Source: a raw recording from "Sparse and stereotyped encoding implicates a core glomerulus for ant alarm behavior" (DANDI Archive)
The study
The authors image odour-evoked calcium in the antennal lobe, the brain's first smell centre, of living clonal raider ants (Ooceraea biroi), and ask how alarm pheromones are represented across glomeruli and how alike this is between individuals. Alarm pheromones, general odorants and a paraffin oil control were given to many ants.

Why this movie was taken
It is one trial of the unilateral alarm pheromone set, not chosen for what it shows. A worker 97-104 days into adulthood carries ObirOrco-QF2, 15xQUAS-GCaMP6s and ie1-DsRed; GCaMP6s in olfactory sensory neuron axons brightens as calcium rises. The alarm pheromone 4-methyl-3-hexanol (3%) is given from 2.3 to 7.3 s. Right antennal lobe; up is lateral, right is anterior, though the picture may be rotated or mirrored. Left panel: fluorescence, dim planes brightened. Right panel: largest dF/F among planes against the first two volumes, black 0% or less, white +156%; falls are not shown. Two-photon, 40 volumes at 0.83 per s, 0-47.18 s; maximum projection of 8 of 33 planes, 35-140 µm deep, so depths overlap. 0.385 µm per pixel. Sideways shifts were corrected per plane; movement or depth drift can still cause speckle, patches or bright edges at right. Bleaching is uncorrected.

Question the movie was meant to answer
Does fluorescence in the antennal lobe change around the odour, and if so where, when and for how long?

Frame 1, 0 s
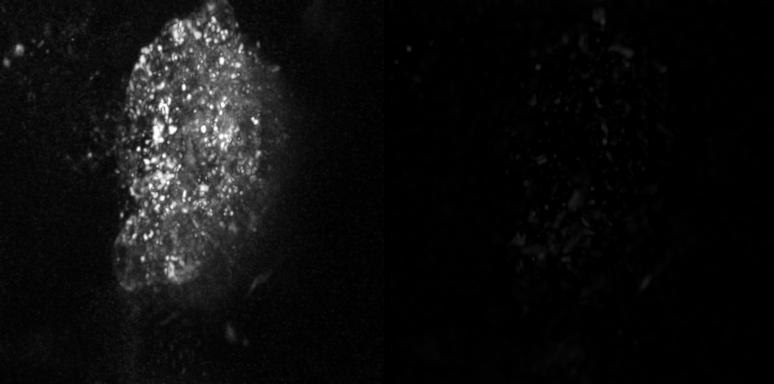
The antennal lobe is the ant's first smell centre. Olfactory sensory neurons in the antenna send their axons here, and in insects generally, axons sharing a receptor converge on one glomerulus, where they signal to projection neurons and local interneurons. Clonal raider ants have about 500 glomeruli, a count linked to their greatly expanded odorant receptor family. GCaMP6s is driven through Orco, the co-receptor these receptors need to form odour-gated channels, so the signal reports calcium in sensory axons, the lobe's input, rather than its output neurons. If 4-methyl-3-hexanol opens channels in the antenna, spikes should reach the terminals and calcium should enter there. The trial tests which glomeruli receive that input, and for how long.

The lobe is now in clean air, 2.3 s before odour. The labelled axons fill an elongated neuropil with a sharp edge along one side, and their resting fluorescence shows its shape. Dense bright puncta are perhaps swollen terminals, or indicator or pigment deposits in this old worker; projected depths blur glomerular borders. The dF/F map shows only faint scattered flecks and no filled glomerulus. This volume helps define the baseline, so near-zero change is expected and does not prove that the neurons are silent.

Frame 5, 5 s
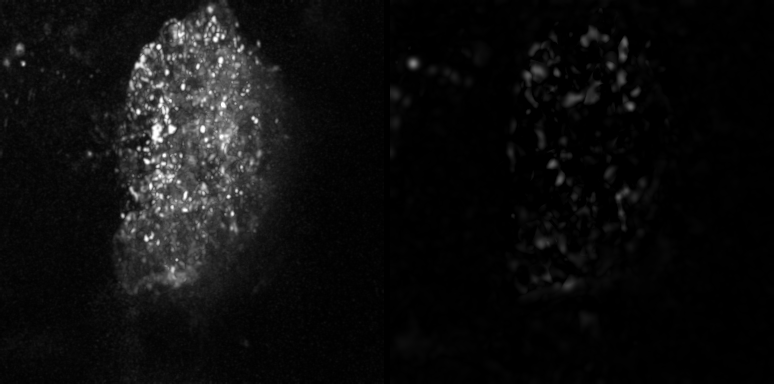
By the nominal timing the antenna has been in 4-methyl-3-hexanol for about 2.5 s, but the sensory axons show no clear glomerular response yet. In the same lab's closely matched recordings, calcium responses were typically not detected in the first five volumes (PMC11265976), so silence at this point is ordinary: odour still has to travel down the tubing, enter the sensilla and drive spikes to the terminals.

What changes instead is the position of the brain. The lobe shifts, probably in depth, by about as much between the two clean-air volumes as in later steps, so odour need not have started it. At its nominally medial end a rounded, glomerulus-like outline seen at rest is lost by 5 s, and small bodies beyond that end drop out of view. The dF/F flecks appear from 2 s because dF/F is measured against the first two volumes; bright puncta then move against that baseline.

A diffuse rise across the medial half at 4 s has largely faded by 5 s. It fills no glomerulus, and the lobe matches rest no better at 4 s than at 2 s, so displacement explains it at least as well as brief axon input. Spontaneous muscle activity or haemolymph pumping could move the brain like this.

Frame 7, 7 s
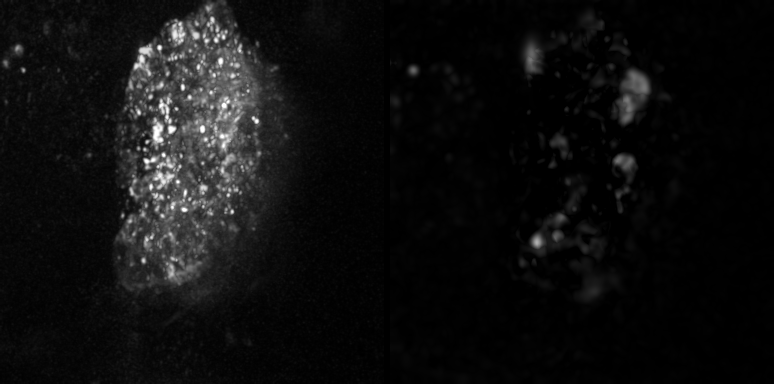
Sensory axons in a few glomeruli probably now carry odour-driven calcium. On the nominally anterior side of the lobe, two adjoining rounded patches and a separate one toward the medial end fill at glomerular size; at 6 s they were faint flecks or a partial ring. A patch on the posterior lateral edge came first: it was already the strongest signal in the lobe at 6 s and it persists at 7 s. Calcium thus builds in place over two volumes while the scattered flecks of 5 s recede. Axons sharing a receptor end together, so receptor activation should fill whole glomeruli like this and leave most of the lobe dark.

The onset, about 4 s after nominal odour onset, fits the usual latency in this preparation, where responses are typically undetected in the first five volumes (PMC11265976); delivery through the tubing probably accounts for much of it. Depth drift remains possible, as the medial margin is still changing shape, and the posterior patch has smeared borders. The small bright medial spot is more doubtful, being the size of a single punctum rather than a glomerulus. Persistence after odour would help decide.

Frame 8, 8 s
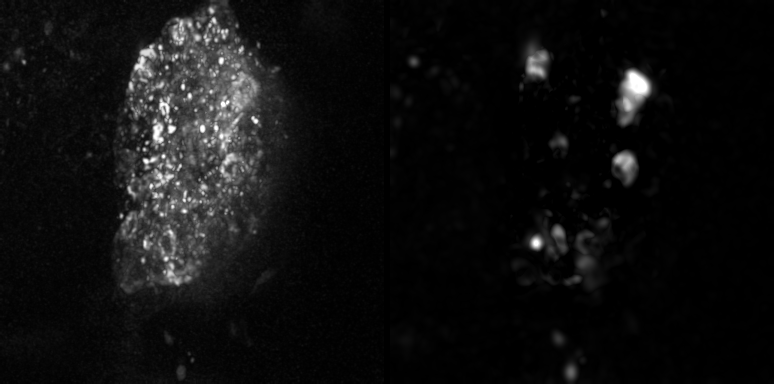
Calcium in the sensory axons of a few glomeruli keeps rising about a second after the nominal end of odour, which strengthens the case for a real response. The most lateral anterior glomerulus already reaches the top of the dF/F scale at its core and now stands out in the fluorescence itself. Its neighbour brightens less, and the separate glomerulus further medially fills out into a complete oval. Flecks across the rest of the lobe fade meanwhile, so depth drift alone is a poor explanation. Late odour arrival, lingering odour, continued firing and GCaMP6s's slow kinetics could all delay the peak.

The posterior lateral patch sharpens and brightens with them, in fluorescence as well as dF/F, so it is a probable fourth responder. In another trial of this ant the same odour lit matching posterior and anterior sites, whereas 6-methyl-5-hepten-2-one lit no anterior site.

At the medial end an oval outline emerges in both signals, perhaps the axon shell of another glomerulus, beside a crescent and the compact spot. Tissue there is still shifting, so these are less certain. New spots beyond the lobe match small bodies newly visible in fluorescence, so they probably reflect movement.

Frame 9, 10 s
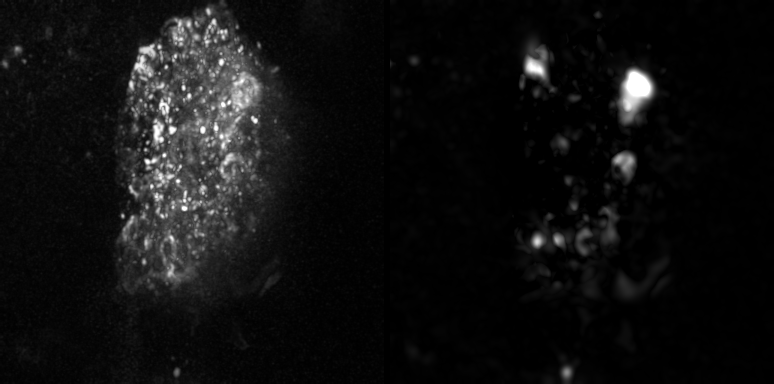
Calcium in the sensory axons of the most lateral anterior glomerulus is still rising more than two seconds after the nominal end of odour. Its dF/F core is now broadly at the top of the scale, so its true peak can no longer be read there. The adjoining glomerulus also gains a little, while the separate oval further medially already dims slightly, keeping its shape and place. The responders are therefore beginning to diverge in time course. Different receptor sensitivities to lingering odour could do this, as could presynaptic inhibition or different calcium clearance; this trial cannot separate them.

The posterior lateral patch also brightens. Its upper part holds steadily raised, as axon calcium would, while its lower part becomes a sharp band where the lobe's edge has changed shape, so movement probably exaggerates a real rise there. At the medial end the compact spot dims, the oval shrinks and the crescent strengthens, while a curved structure beyond the lobe comes into view. Depth drift must shape some of these mixed changes, so whether the medial oval responds stays open. A faint central patch persists and remains a weak candidate.

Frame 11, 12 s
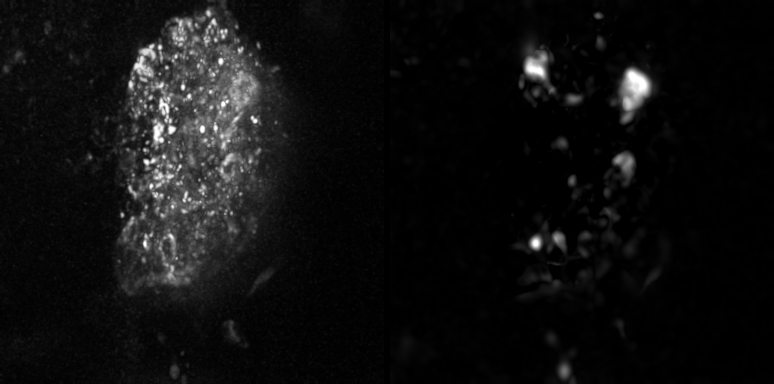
Calcium in the sensory axons of the most lateral anterior glomerulus is now falling, about four to five seconds after the nominal end of odour. Its saturated core narrows at 11 s and is much smaller by 12 s, and the glomerulus dims in the fluorescence too. The fall is steady while the lobe still shifts back and forth, so it probably reflects weakening input and calcium clearance, slowed in the readout by GCaMP6s. Its neighbour has lost about a third of its peak and the separate oval about a quarter, yet both keep their filled shapes, so the response outlasts the odour in all three.

The posterior lateral patch drops at 11 s and returns at 12 s, in step with a small body beyond the medial end that vanishes and reappears. Its lower band swings with that movement, but its upper part stays raised and its fluorescence stays above rest in every volume. The likeliest reading is a responding glomerulus at the lobe's edge whose apparent strength is modulated as it moves through depth. The medial shapes also change form between volumes, which again shows depth shifts. The central patch stays faint and uncertain.

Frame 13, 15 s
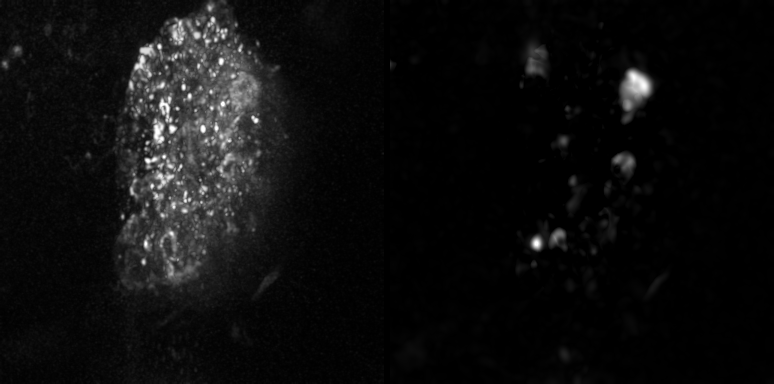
Calcium in the sensory axons of the three anterior glomeruli is clearing at different rates, and all remain above baseline more than seven seconds after the nominal end of odour. The most lateral dims gradually through 13 and 15 s and remains by far the strongest. Its neighbour falls fastest, to under half of its peak, and the separate oval to about half, though both keep their outlines. Lingering odour or continued firing probably helps sustain the lateral signal, since GCaMP6s decay alone would be expected to run faster, but this trial cannot separate them.

By 15 s the scattered flecks have largely cleared and the small bodies beyond the medial end have faded, so the tissue is probably nearer its resting depth. At that step the lower band of the posterior lateral patch collapses, as a displaced edge would, while its upper part dims only modestly and stays above rest in fluorescence. The patch had also stayed bright at 13 s, when the small body was already gone, so movement does not account for all of it. A medial crescent is strong only at 13 s and is suspect. The compact medial spot stays bright, but it is one small punctum that fills no glomerulus, so displacement remains at least as likely as a response.

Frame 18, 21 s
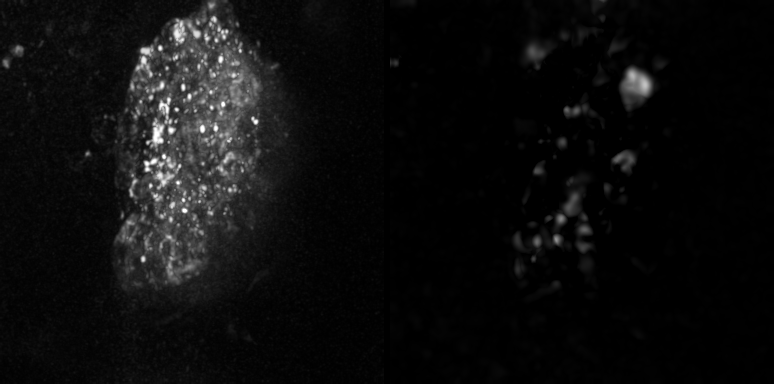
Calcium in the sensory axons of the most lateral anterior glomerulus keeps clearing slowly, and about 13 s after the nominal end of odour it is still the strongest signal in the lobe, at roughly half its peak. It dims gradually but keeps its outline, while the neighbour joined to its medial side fades almost to nothing and the thin tail below it disappears. The separate oval dims and shrinks to an arc by 17 s, varying in shape afterwards, so its decay is harder to separate from movement. Such a long tail probably needs lingering odour, continued firing or slow calcium clearance in the terminals.

The lobe is still shifting: flecks flare across its medial half at 16, 19 and 21 s and are sparser at 17 and 18 s. The compact medial spot dims as those flecks rise and recovers by 18 s, as a displaced punctum would. The posterior lateral patch fades over these volumes as a response would, but it also flickers between a band and a haze, so its return to baseline cannot be timed. A diffuse central-medial patch strengthens with the flecks and is not convincing.

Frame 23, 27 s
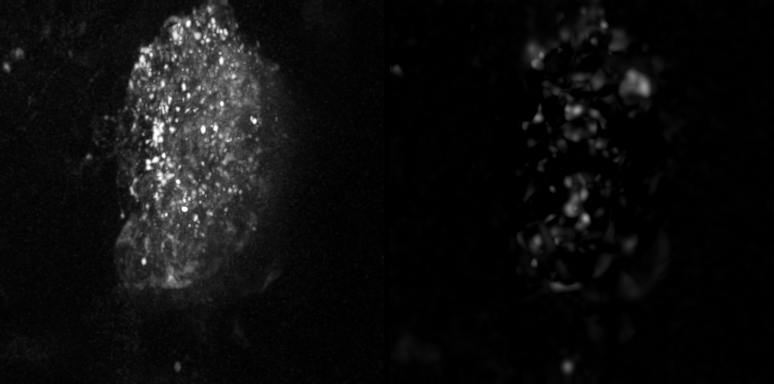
Calcium in the sensory axons of the most lateral anterior glomerulus is still clearing, nearly 20 s after the nominal end of odour. Its dF/F drops by about a quarter at 22 s, then declines only gently to 27 s with its outline intact. A step and a plateau suggest that the shifting lobe shapes part of the curve. The slow decline itself probably reflects a long tail of input or slow calcium clearance, while uncorrected bleaching could make it look faster. The separate oval shrinks from an arc to small fragments by 25 s and is lost among flecks at 27 s, so its axons seem to return toward baseline sooner, though movement blurs the timing.

Flecks spread along the lobe at 25 s and strengthen at 27 s, as the medial end changes shape and a small body appears beyond it. This looks like renewed depth drift, not a second response: the signal is scattered and fills no glomerulus, and the central-medial patch brightens with it.

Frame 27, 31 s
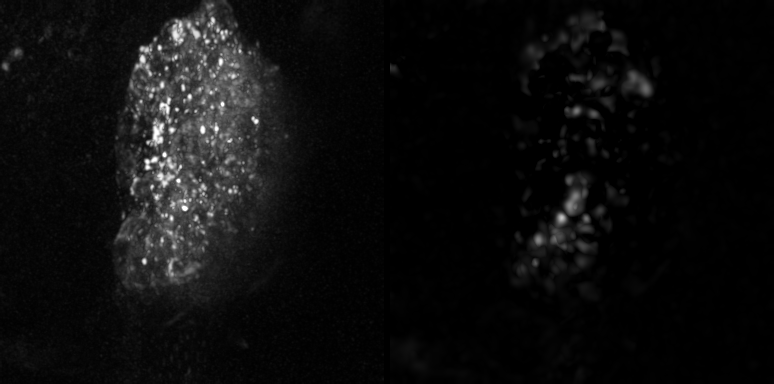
Calcium in the sensory axons of the most lateral anterior glomerulus keeps draining slowly and is still above baseline about 24 s after the nominal end of odour. Its dF/F holds through 28 s, then eases down to 31 s, when its outline also looks smaller and less even, so a slight depth change may add to the last step. A long tail of input or slow clearance still fits, and no other anterior glomerulus shows a clear remaining response.

The central-medial patch gathers into a smooth oval at 28 s and persists to 31 s, although the small body beyond the medial end has vanished. That makes movement a less complete explanation than at 27 s, and a late, weak calcium rise is possible. However, the haze and flecks along the lateral end thin at 29 s and return by 30 s, the medial end still differs from rest, and a neighbouring spot brightens abruptly at 30 s among shifting rings and flecks. Sustained displacement therefore remains more likely.

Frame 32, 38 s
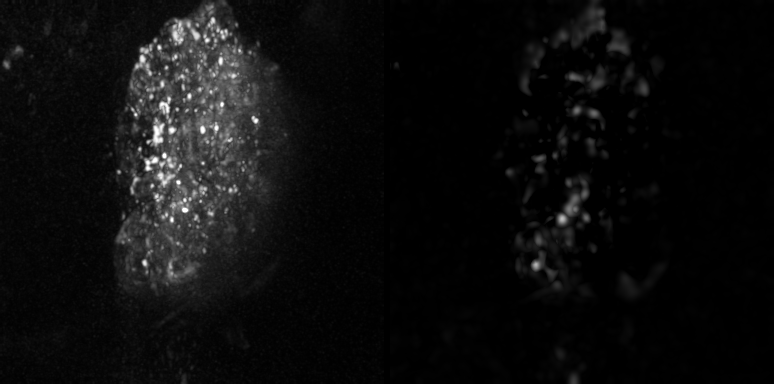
Calcium in the sensory axons of the most lateral anterior glomerulus is now close to baseline, about 30 s after the nominal end of odour. Its dF/F eases down through 34 s, leaves a small compact core at 35 and 36 s, and is a dim fragment by 38 s. The last step coincides with another lobe shift, so the exact end of the response cannot be timed. A slowly draining tail of input or calcium still fits, with bleaching perhaps exaggerating the fall.

The central-medial patch dims from 33 s to 35 s and partly recovers by 38 s as a narrower shape, while two spots beside it trade brightness: one leads at 31 s, the other at 34 and 35 s, then the first again at 38 s. Over the same volumes a streak and small bodies outside the lobe come and go, and haze along the lateral edge clears and returns. This favours rocking in depth over a late calcium rise, and no glomerulus newly fills.

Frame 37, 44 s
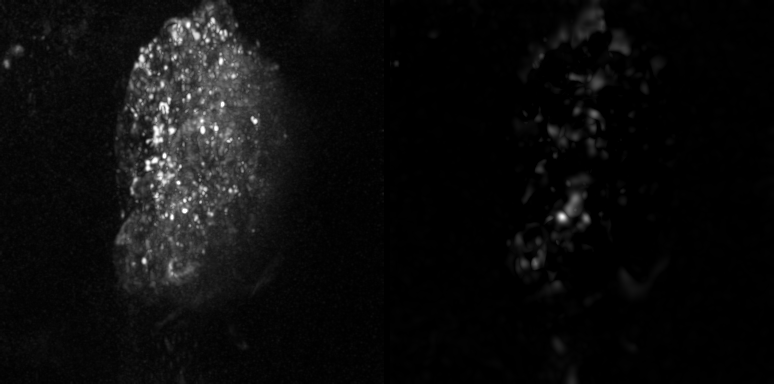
The odour response in the sensory axons has essentially ended. About 36 s after the nominal end of odour, the most lateral anterior glomerulus no longer holds a filled dF/F shape, and only faint haze and specks flicker at its site. Its axons have probably returned close to resting calcium, although bleaching could hide a small remainder. No other anterior glomerulus refills.

The lobe keeps rocking in depth. At 40 s, bands flare along its medial edge just as small bodies appear beyond it, and both are largely gone a volume later. The two central-medial spots also trade the lead: one is clearly brighter at 39, 42 and 44 s, while the other draws level at 40 s and leads at 41 s, as displaced puncta would.

The elongated patch beside them is steadier, persisting in every volume. Its late, gradual onset is not tied to the odour; lasting displacement from baseline is likeliest, but weak spontaneous calcium remains possible.

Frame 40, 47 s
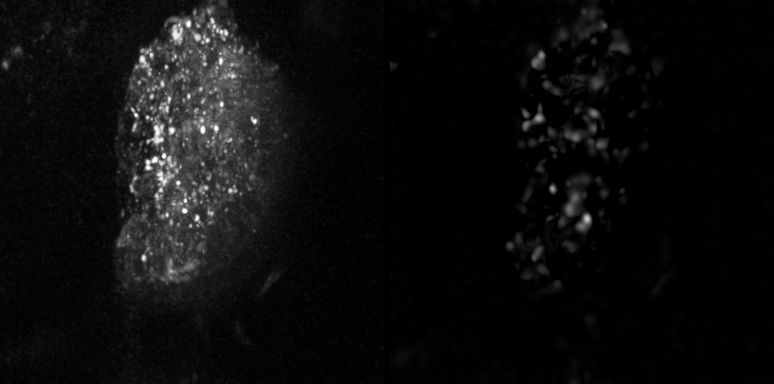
The sensory axons end the trial with no filled glomerulus at the anterior response sites, only dim haze and flecks, so the odour response has not returned. The lobe is still rocking: a three-pointed cluster flares at 45 and 47 s and nearly vanishes at 44 and 46 s, and a small patch on the posterior lateral edge rises and falls with it. The two central-medial spots swap the lead in the same rhythm. Such repeatable switching within 1.2 s suits displaced bright structures better than GCaMP6s signals. Haemolymph pumping or muscle activity may drive it, and sparse sampling could hide a faster rhythm. The elongated patch between the spots stays fairly steady and unexplained.

Overall, the trial supports sparse input to about three anterior glomeruli and probably a posterior lateral one, emerging at 6-7 s and outlasting the odour. The most lateral anterior glomerulus was strongest, near its maximum around 10 s and fading over roughly 25-30 s. Matching sites respond when this ant gets the same odour again, and the anterior sites stay flat to 6-methyl-5-hepten-2-one, which makes a link to 4-methyl-3-hexanol likely; a paraffin oil trial would be the stricter control.

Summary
Olfactory sensory neurons carry odour signals from the antenna into the antennal lobe, where axons sharing a receptor are expected to fill one glomerulus. Orco-driven GCaMP6s therefore reports calcium in the lobe's input. Before odour, the axons showed no filled glomerulus in dF/F. A posterior lateral patch appeared at 6 s, and two adjoining anterior glomeruli and a separate one further medially filled by 7 s, about 4-5 s after nominal odour onset, while most of the lobe stayed dark. All were clear at 8 s, after odour had nominally ended. The most lateral anterior glomerulus was strongest, reaching the top of the scale at 8 s, peaking near 10 s and falling from 11-12 s to about half by 20 s. Its neighbour fell below half by 15 s and had almost gone by 21 s; the medial oval was in fragments by 25 s. The most lateral stayed raised at 31 s, was nearly at baseline by 38 s and showed no filled shape by 44-47 s. The lobe shifted throughout, probably in depth, creating flecks and patches that resembled responses elsewhere.

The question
Yes, probably, in a few places. Fluorescence rises in about three anterior glomeruli and in a posterior lateral one. They appear at 6-7 s, stand out at 8 s and persist at 15 s; only the most lateral anterior one remains clear at 31 s, and no response site is filled at 47 s. The strongest signal therefore lasts roughly 25-30 s after its peak. Glomerular shape, a smooth time course and stability while surrounding flecks come and go support real calcium. So do other trials: a second trial of this ant with the same odour lit matching anterior and posterior lateral sites, another ant showed a similar arrangement, and 6-methyl-5-hepten-2-one left this ant's anterior sites flat. Sparse alarm-pheromone input is also known from the same species, in which only a few of about 500 glomeruli respond (PMC11265976). The lower band of the posterior patch is exaggerated by movement. An oval at the medial end is a possible further responder; the compact medial spot and late central-medial patches are not convincing. Movement blurs onset and end, overlapping depths limit the count, bleaching is uncorrected, and no paraffin oil trial was compared.

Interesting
1. The most lateral glomerulus drains far more slowly here than its adjoining neighbour. Its receptor may be more sensitive to lingering odour, or its terminals may differ in presynaptic inhibition or calcium clearance. The long tail recurs in a second trial of this ant, but there the neighbour and oval last nearly as long, so I am fairly sure of the tail and less sure of the difference. Measuring odour decay at the antenna, recording the sensory neurons and blocking GABA receptors would separate these causes.

2. The lobe rocks in depth from the first volumes, before odour, to the end. That points to spontaneous haemolymph pumping or muscle activity rather than a reaction to the pheromone, though odour or airflow could still add to it. The movement is likely; its cause is unknown. Faster imaging with video of the ant, comparing pheromone, paraffin oil and no airflow, would test this.

3. Dense bright puncta occupy the neuropil even at rest. In this old worker they may be swollen terminals, indicator aggregates or autofluorescent pigment. Their presence is certain, their identity a guess. Emission spectra, young and non-transgenic ants, and electron microscopy could identify them.

